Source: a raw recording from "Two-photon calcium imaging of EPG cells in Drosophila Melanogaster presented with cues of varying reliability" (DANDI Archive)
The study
The authors image EPG head-direction (compass) neurons in head-fixed Drosophila walking on an air-supported ball, with a visual stripe and/or wind as direction cues, to ask how cue reliability shapes the head-direction signal and how cues are combined and learned.

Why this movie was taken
It is one of many recordings in the collection, not chosen for its content. An adult female (fly 68, 60D05/GCaMP7f) sees a bright stripe rotating in open loop, independent of her turns; its speed, direction and position are not in the file. GCaMP7f brightens with calcium, a proxy for activity. The protocerebral bridge runs across the frame; each half maps the full circle of directions. Top: fluorescence, mean of 12 planes. Bottom: same view, rise above each pixel's 20th percentile in this clip, more smoothed; leftover brain movement can show there. 138 frames, 0 to 29.88 s, about 0.22 s apart, two volumes averaged per frame. Rigid in-plane motion corrected; bleaching not. Depth is lost; scale not recorded; the view is rotated and may be mirrored. Ball heading (cumulative degrees, 1 s samples to 27 s) reaches -102 by 3 s, then stays between -171 and -84.

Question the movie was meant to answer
How, if at all, does EPG activity across the bridge change over time while the stripe rotates independently of the fly, and how does it relate to her turning?

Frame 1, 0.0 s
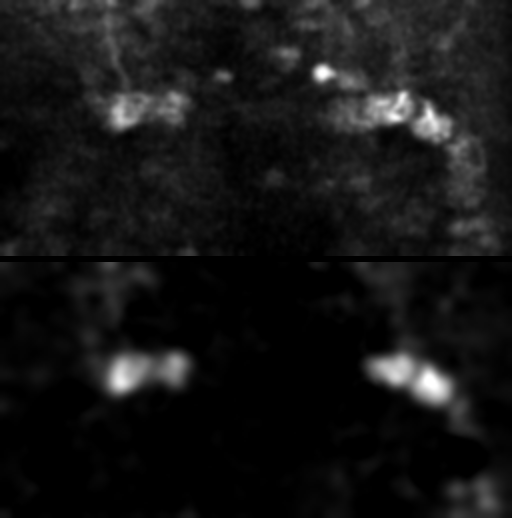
The EPG neurons hold this fly's compass. Each takes input in a wedge of the ellipsoid body, the ring that lies outside this view, and sends an axon to one glomerulus of the protocerebral bridge. In other work, local excitation and broad inhibition confine activity to one bump on the ring. Because EPGs from neighbouring wedges project to opposite halves of the bridge, that bump appears here twice. PEN neurons push it when the fly turns, while visual ring neurons tie it to landmarks through plastic inhibition. Normally these inputs agree; a stripe rotating independently of her steps sets them in conflict, so the bump could follow the stripe, her turning, or a compromise.

At this moment the compass holds one direction: GCaMP7f reports high calcium in about two adjacent glomeruli in each half of the bridge, while the glomeruli nearest the midline are quiet. The paired peaks rise well above their own baseline, as expected from two copies of one bump. The bright spot above the bridge near the midline is absent from the rise map, so its fluorescence is near baseline; it is probably a cell body or a neurite bundle. One frame cannot say which cue sets this heading.

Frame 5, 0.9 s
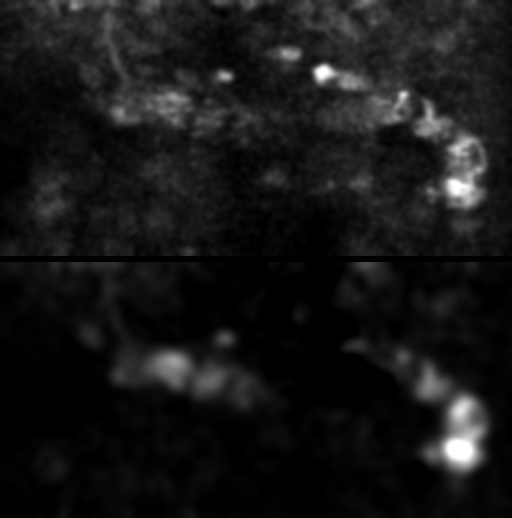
The compass is rotating. Activity passes from glomerulus to glomerulus in the same sense along both halves of the bridge: away from the midline in one half, toward it in the other. One bump travelling around the ring should do just that, which supports reading the paired peaks as two copies. In the outward-moving half the lateral glomeruli light up by 0.2 to 0.4 s while the original pair is still bright. That pair then fades, leaving the peak about two glomeruli further out, roughly 90° at 45° per glomerulus. The temporary widening probably reflects the new EPGs firing before GCaMP7f's calcium signal decays in the old ones.

The other copy makes the same move. It looks weaker because the midline glomeruli it enters are faint at all times, but relative to each glomerulus's own range the two copies stay within about 10° of each other. Her heading changes by 57° in the first second, less than the bump does, so PEN neurons may drive part of this rotation. The stripe's visual input could supply the rest; without its position, the shares cannot be separated.

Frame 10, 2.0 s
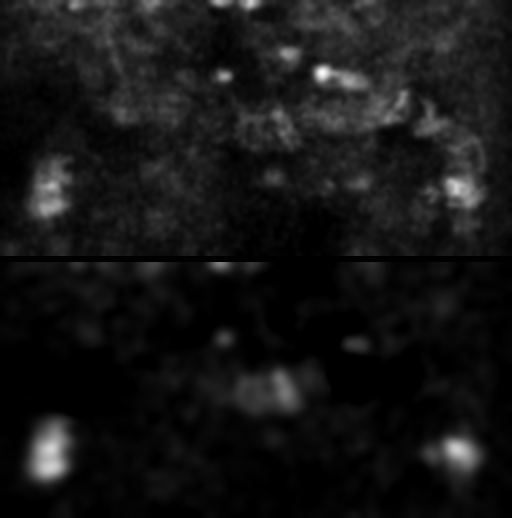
The compass keeps rotating in the same sense and reaches the seam where the bridge cuts the circle of directions open. In the half where the bump was heading inward, the mid-half glomeruli fade after 1.1 s as activity moves to the midline. That half's most lateral glomerulus, faint at 1.3 s, is bright by 1.5 s. In the other half the outermost glomerulus stays active while its inner neighbour fades.

The new lateral signal is probably not a second bump. The two ends of each half represent neighbouring directions, so a single bump at the seam should light both the lateral ends and the midline, as it does here. From 1.7 to 2.0 s the pattern barely moves, so the rotation has slowed or paused.

The bump covers about 65° between 0.9 and 2.0 s, whereas her heading changes by about 25° between the 1 and 2 s samples. Both could belong to one turn read at a gain above one, but a visual drive adding to her turning is as likely; the unknown stripe position leaves the driver unresolved.

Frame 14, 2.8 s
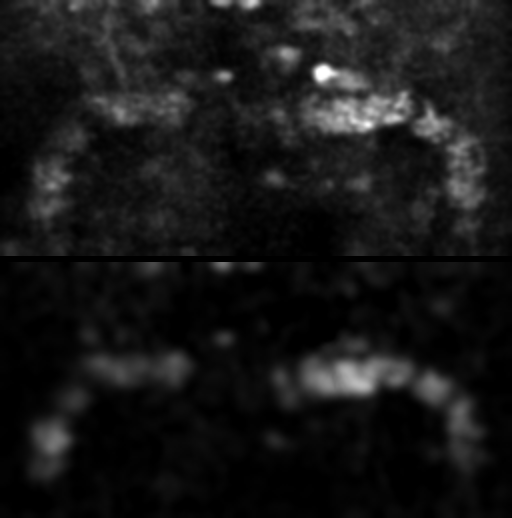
The compass resumes rotating after its pause, in the same sense, and then loses its narrow profile. From 2.2 to 2.6 s, EPG activity spreads outward from the midline in the half where it had reached the lateral end. In the other half, it edges inward from the lateral end. These matched shifts support a single bump crossing the seam.

By 2.8 s the peaks have moved one to two glomeruli further in the same order, but the profile is broad: the first half is active along most of its length, the other half's mid-glomeruli have begun to light up, and the old lateral peaks are dimming. GCaMP7f decay and frame averaging would blur a fast rotation, and the bump now covers roughly 110° in 0.9 s. Glomeruli well ahead of the leading edge are also rising faintly, so the bump may be broadening because stripe and self-motion inputs disagree.

Her heading changes by only about 20° between the 2 and 3 s samples. Turning at unit gain therefore cannot account for a shift this large, which points toward the stripe, although sparse samples could miss a brief turn and return.

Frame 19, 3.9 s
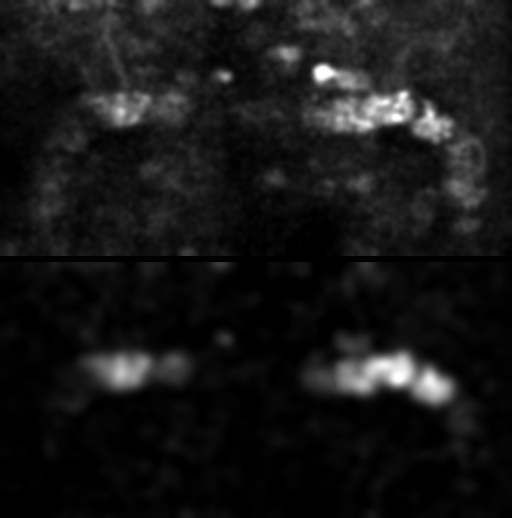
The compass narrows again, having nearly closed a full circle: the bump is back within about one glomerulus of where it sat at 0 s. By 3.3 s the EPGs at both lateral ends and nearest the midline have fallen close to baseline, while mid-half glomeruli in both halves have brightened. Renewed local excitation and broad inhibition would produce this; the old signal fades at a pace consistent with GCaMP7f decay.

In one half the midline-side EPGs dim as those further out brighten, as in a continuing rotation. In the other, activity passes from the lateral end through the next glomerulus and then to the mid-half. That intermediate glomerulus is faint at all times, so the step looks like a jump, but relative to its own range it peaks in turn. The broad pattern at 2.8 s was thus mostly a fast rotation.

From 3.5 to 3.9 s the bump nearly holds its place; small changes in the balance between neighbouring glomeruli do not establish a reversal. In about 3 s it has travelled some 330° while her heading changed by about 100°, so most of this circle was probably driven by something other than her turning at unit gain, most simply the stripe.

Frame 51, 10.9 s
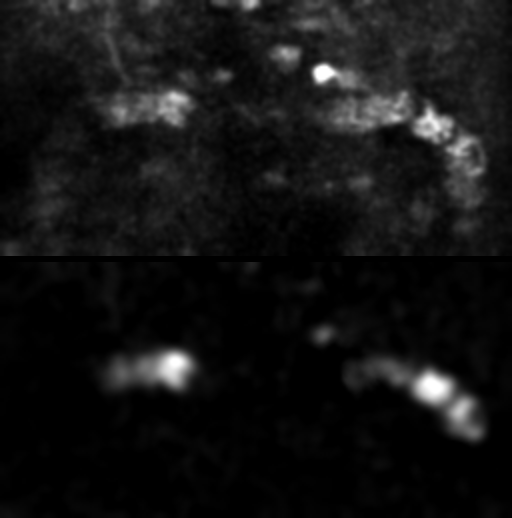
The compass makes two round trips between its mid-half heading and the seam. By 5.2 to 5.9 s EPGs at one lateral end and at the opposite half's midline are active; by 7.2 to 7.6 s both copies are strong mid-half again. On the second trip, from 7.9 to 9.4 s, activity moves outward in the half where it first moved inward, and inward in the other: the opposite sense to the opening rotation. By 10.9 s the copies are strong again, one to two glomeruli from their 3.9 s places.

Both returns pass through a state with two groups of active EPGs in each half, about three glomeruli apart, at 6.3 to 6.8 s and 10.3 to 10.5 s. One group has stepped back from the seam; the other appears on the far side and then becomes the new bump. A single sliding bump would not look like this, so the return is probably a handover between two headings. Local excitation and broad inhibition may let the weaker group survive briefly while visual input builds the other; GCaMP7f decay would prolong it.

Her sampled heading stays within 1° from 8 to 11 s, while the bump reaches the seam and comes back. Turning therefore cannot drive this trip unless it slipped between samples. The stripe most likely does.

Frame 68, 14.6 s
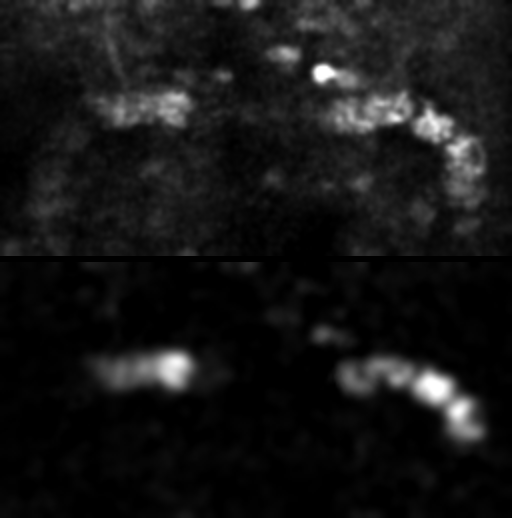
The compass makes another round trip, and again the return looks like a handover. From 10.9 to 12.6 s EPG activity moves outward in one half of the bridge and inward in the other. By 13.3 s it sits at one half's lateral end and in the opposite half's midline glomeruli. At 14.0 s both copies have stepped back by about one glomerulus. At 14.2 to 14.4 s each half then holds two groups about three glomeruli apart, the stepped-back one and a new one on the far side. By 14.6 s the new group dominates, and both copies occupy nearly their 10.9 s places. The first step retraces the outward path, but the large step does not, so neither a full reversal nor a completed circle is established.

GCaMP7f signal falls to about half its usual peak at 12.2 to 12.6 s even after allowing for each glomerulus's own range, then recovers in the lateral copy by 13.3 s. Her sampled heading hardly changes here, so reduced activity while she is not turning is one possibility; cue conflict or fast movement are others.

The outward excursion spans about four glomeruli, near 190°. Her heading changes by only about 4° between 11 and 13 s. Turning is thus an unlikely cause, and the return to one heading suggests that a repeating stripe position sets it.

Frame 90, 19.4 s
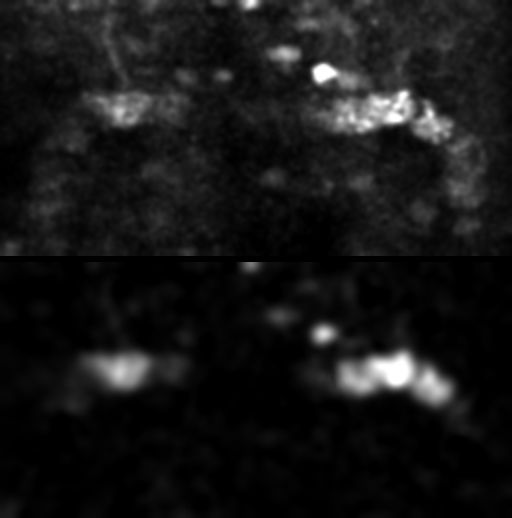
The compass makes another round trip and then starts out again, and the excursions now look rhythmic rather than like drift. From 14.6 to 17.2 s EPG activity passes outward to the lateral end of one half and inward to the midline in the other. By 17.9 s both copies have stepped back from the seam by about one to two glomeruli. At 18.1 to 18.3 s a second group joins on the far side of each half, and by 18.5 to 18.8 s the two have merged into strong mid-half copies. The smoother merging here favours retracing more than earlier returns did, but the far-side group shows that the bump does not simply slide back. At 19.4 s the bump has shifted outward again, much as at 16.1 s.

The lateral extremes, near 9.4, 13.4 and 17.2 s, are about 3.9 s apart. Such regularity suggests a periodic driver, probably the stripe coming round to the same position. From 15 to 17 s her sampled heading varies by only 9° while the bump crosses some 160°, so rhythmic turning is a poor alternative.

Activity is spread rather than lost at 17.9 to 18.3 s. The spot above the bridge rises more strongly than before and so do smaller spots near it, so brain movement in depth is as likely as calcium in a cell body.

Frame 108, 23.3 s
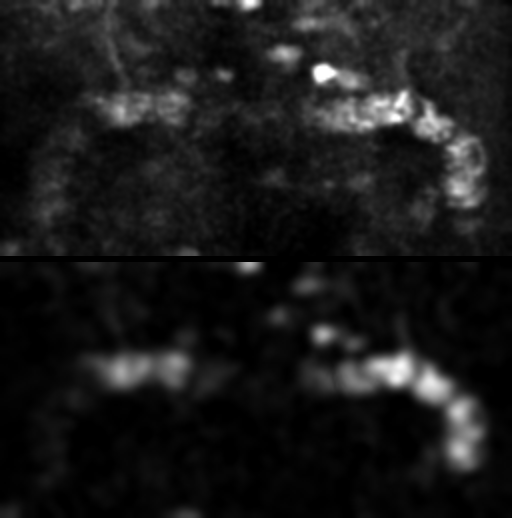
The compass makes a further round trip on nearly the same schedule, then broadens. EPG activity moves to the lateral end of one half and the opposite half's midline by 20.9 to 21.4 s, about 3.9 s after the 17.2 s extreme. This recurrence strengthens the case for a periodic driver tied to the stripe.

At 22.0 to 22.2 s each half again holds a stepped-back group and a separate far-side group three glomeruli away, so the handover between two headings is now a regular part of the cycle. The signal is spread out here rather than weak: activity summed over the bridge is near its highest by 22.2 s. By 22.7 s both copies are strong again, between one and two glomeruli beyond their 19.4 s places.

At 23.3 s the peaks dim while EPGs on both flanks rise, in both halves once each glomerulus's own brightness is allowed for. GCaMP7f decay may preserve some old activity, but newly rising flanks suggest weaker confinement, as if inputs supported headings on either side. Her sampled heading drifts from about -129° to -171° by 22 s and back to -133° at 23 s, so a conflict with self-motion is possible, though this slow drift has nothing like the bump's rhythm.

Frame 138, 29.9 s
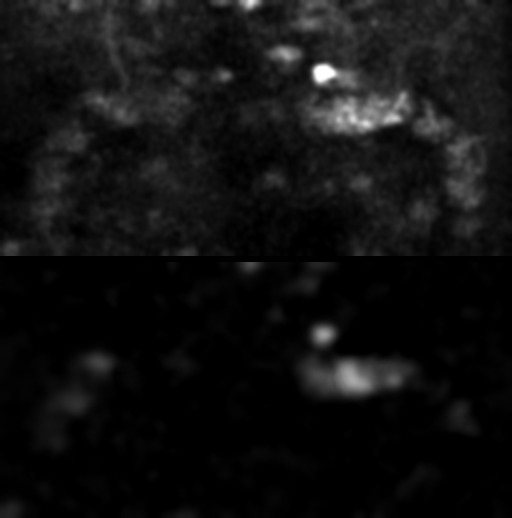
The compass crosses the seam once more in the sense of its opening rotation, then makes a further cycle of about 3.8 s and ends partway back. From 23.6 to 24.4 s EPG activity moves to the lateral end of the half where it first moved outward and toward the midline in the other. By 24.9 to 25.1 s it has shifted across the seam to the opposite lateral end. A weaker group on the other side of the seam rises at the same time, so input may support both routes. Her heading barely differs between the 23 and 24 s samples, and then changes opposite to her early turn, so turning does not explain why the sense repeats.

At 26.0 to 26.2 s two groups three glomeruli apart again precede strong mid-half copies. From 27.0 to 28.8 s these move to the seam in the usual later sense. At 29.4 to 29.9 s both copies step back by one to two glomeruli. This resembles a reversal, but earlier cycles did the same just before the far-side group appeared, and the recording ends there.

GCaMP7f signal is brightest mid-half largely because those glomeruli are brighter throughout; at the seam the active glomeruli reach their own usual peaks. Fewer EPGs are active after 27.7 s than in most earlier cycles. The stripe remains the likeliest driver of a rhythm that her sampled heading, which ends at 27 s, does not share.

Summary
EPG neurons hold heading as one activity bump on the ellipsoid-body ring and copy it to each half of the bridge (PMC9477501). In other work, PEN neurons push the bump when the fly turns (PMC5440168), and visual ring neurons pull it toward landmarks through plastic inhibition (PMC12724720).

Here the two copies stay matched whenever the bump is narrow. It first turned almost a full circle, about 330° in 3 s, returning to within one glomerulus of its start. It then cycled between mid-half and the seam, reaching the seam at about 2.0, 5.7, 9.4, 13.4, 17.2, 21.2, 25.0 and 28.9 s, a period near 3.85 s. From about 7 s most trips to the seam ran opposite to the opening rotation; the one at 23.3 to 25.1 s ran mainly with it. All six completed returns after 5.9 s passed through a state with two active groups in each half, about three glomeruli apart, before one bump re-formed.

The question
Largely answered. EPG activity changes rhythmically across the bridge, covering about 130° to 190° per later trip, with a period of about 3.85 s.

It has little relation to her turning. Her sampled heading stayed within 1° from 8 to 12 s while the bump went to the seam, came back and set out again. Second-to-second changes of bump and heading are uncorrelated (about -0.02), whereas in a closed-loop recording from another fly of this dataset they are clearly related (about -0.68). In two other open-loop recordings the bump moved without turning: this same fly's bump made a turn in about 16 s with heading nearly fixed from 3 s, and a standing fly's bump repeated every 3.7 s. The stripe is therefore the likeliest driver, and 3.85 s may be one revolution. This remains inference: stripe position is missing, heading is sampled each second and ends at 27 s, and turning may have helped during the first 3 s.

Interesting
1. The bump mostly goes one way to the seam and then seems to be handed over to a distant group, rather than sliding back or closing the circle. A visual map that favours two headings, or a stripe crossing a gap in the display, could do this; some fly arenas have such a gap (PMC5328262), but this rig's layout is not in the file. The two-group state is fairly certain, its cause is not. Stripe position aligned with the bump, at faster frame rate or with voltage imaging, would test it.

2. The bump's sense of rotation at 0 to 3 s and 23.3 to 25.1 s is opposite to most other trips to the seam. Early turning may have added to visual drive the first time, but her heading barely changed as the second crossing began. Confidence in the sense is good for the first and moderate for the second; repeating the same stripe path while she stands and while she turns would separate the causes.

3. The spot above the bridge near the midline is at baseline for the first 3 s, rises from about 4 s and is highest between 18 and 26 s. Smaller spots near it rise too, and its fluorescence is saturated in the upper view, so slow depth movement is as plausible as calcium in a cell body. A calcium-insensitive second fluorophore and single-plane tracing would decide.

